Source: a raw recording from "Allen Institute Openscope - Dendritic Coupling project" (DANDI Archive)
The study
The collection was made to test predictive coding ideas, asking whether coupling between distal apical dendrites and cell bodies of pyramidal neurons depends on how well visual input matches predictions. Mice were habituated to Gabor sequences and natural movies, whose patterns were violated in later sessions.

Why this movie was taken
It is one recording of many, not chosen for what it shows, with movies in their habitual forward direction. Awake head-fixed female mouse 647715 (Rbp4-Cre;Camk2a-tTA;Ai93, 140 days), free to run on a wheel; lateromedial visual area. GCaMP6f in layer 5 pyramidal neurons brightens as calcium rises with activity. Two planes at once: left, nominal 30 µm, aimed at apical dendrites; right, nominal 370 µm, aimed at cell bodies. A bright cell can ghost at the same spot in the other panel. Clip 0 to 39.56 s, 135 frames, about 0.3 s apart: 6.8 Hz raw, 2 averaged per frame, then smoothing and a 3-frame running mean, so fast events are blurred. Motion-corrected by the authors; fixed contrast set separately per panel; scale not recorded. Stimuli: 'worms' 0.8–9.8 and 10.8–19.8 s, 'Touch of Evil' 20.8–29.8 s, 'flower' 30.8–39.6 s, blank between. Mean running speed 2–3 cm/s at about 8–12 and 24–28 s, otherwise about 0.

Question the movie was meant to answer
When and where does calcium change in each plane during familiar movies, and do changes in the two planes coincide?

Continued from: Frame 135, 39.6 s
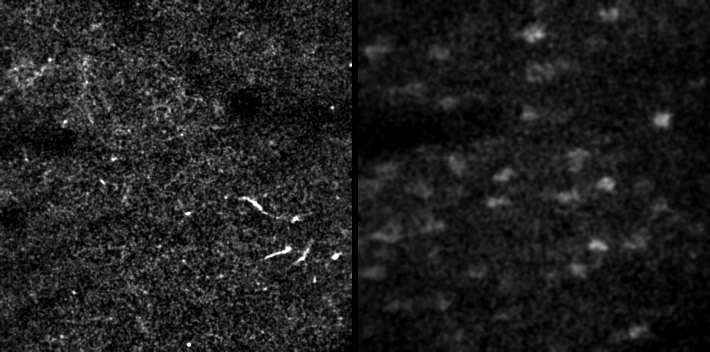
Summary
Layer 5 pyramidal neurons link a deep cell body to an apical tuft near the pia. Somatic spikes and dendritic spikes can each admit calcium, which GCaMP6f reports. Here activity was sparse, passing between a few neurons while most stayed near baseline. During the first "worms", somata were active at about 2.7 s, 7 s and 9–10 s, and thin tuft-plane processes joined the first two. Part of this returned 10 s later in the second showing: one cell at 13.6 s, and two somata with the same tuft-plane processes at 17 s. A group of deep cells and patches was bright at the start, again just after the first "worms" and, weakly, after the second. Around running onset, 23.6–25 s, both planes were strongly active. A tuft event at 26.9–27.5 s overlapped the start of the broadest somatic volley (27.2–28.3 s). During "flower", three somata rose at 31.6–32.5 s, the early burster fired again at 33.1 s with a tuft event at 34 s, and a strong dendritic signal arrived at 39.3–39.6 s. Somatic calcium usually cleared over one to several seconds.

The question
The movie answers this partly. It shows when and where calcium changed: scattered somata, and thin processes in separate patches of the tuft plane. Coincidence was inconsistent. Both planes rose near 3, 7, 11.5, 17, 24, 27 and 34 s; somata dominated at 10.0, 14.8 and 32 s; dendrites dominated at 22 and 39.6 s. Between the two "worms" showings, the patterns in each plane matched best at the same movie moment, so part of the activity in both planes was probably driven by the movie. Shared identity is unproven, so mismatches do not show uncoupling, nor do overlaps show coupling. Bright somata also leave a faint ghost in the tuft plane, and averaging hides order within a few tenths of a second.

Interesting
1. About 6–7 s into "worms", the same beaded process, several short tuft segments and two somata lit up in both showings, once before running and once with the mouse still. Confidence is good that this is more than chance, since different movies gave no such match; it is moderate that the movie drove it, from two showings. The beads also lit at 22 s without those somata, so they need not belong to them. Many repeats would test it.

2. Clusters of thick, smooth processes reached the display ceiling at 24.5 s and 39.6 s. This could be a tuft calcium spike or a back-propagating burst. In other layer 5 recordings tuft events seldom lack a somatic partner (PMC6974354), so the parent at 39.6 s may be unsampled. Tracing branches to their soma would decide.

3. Many thin processes flashed for only about one 0.3 s sample, while somata lasted longer. Dendritic transients are known to be faster than somatic ones (PMC6974354), but firing that continues in the soma or a tiny focal change would look similar, and the averaging hides true decay. Faster imaging of identified pairs would separate these.

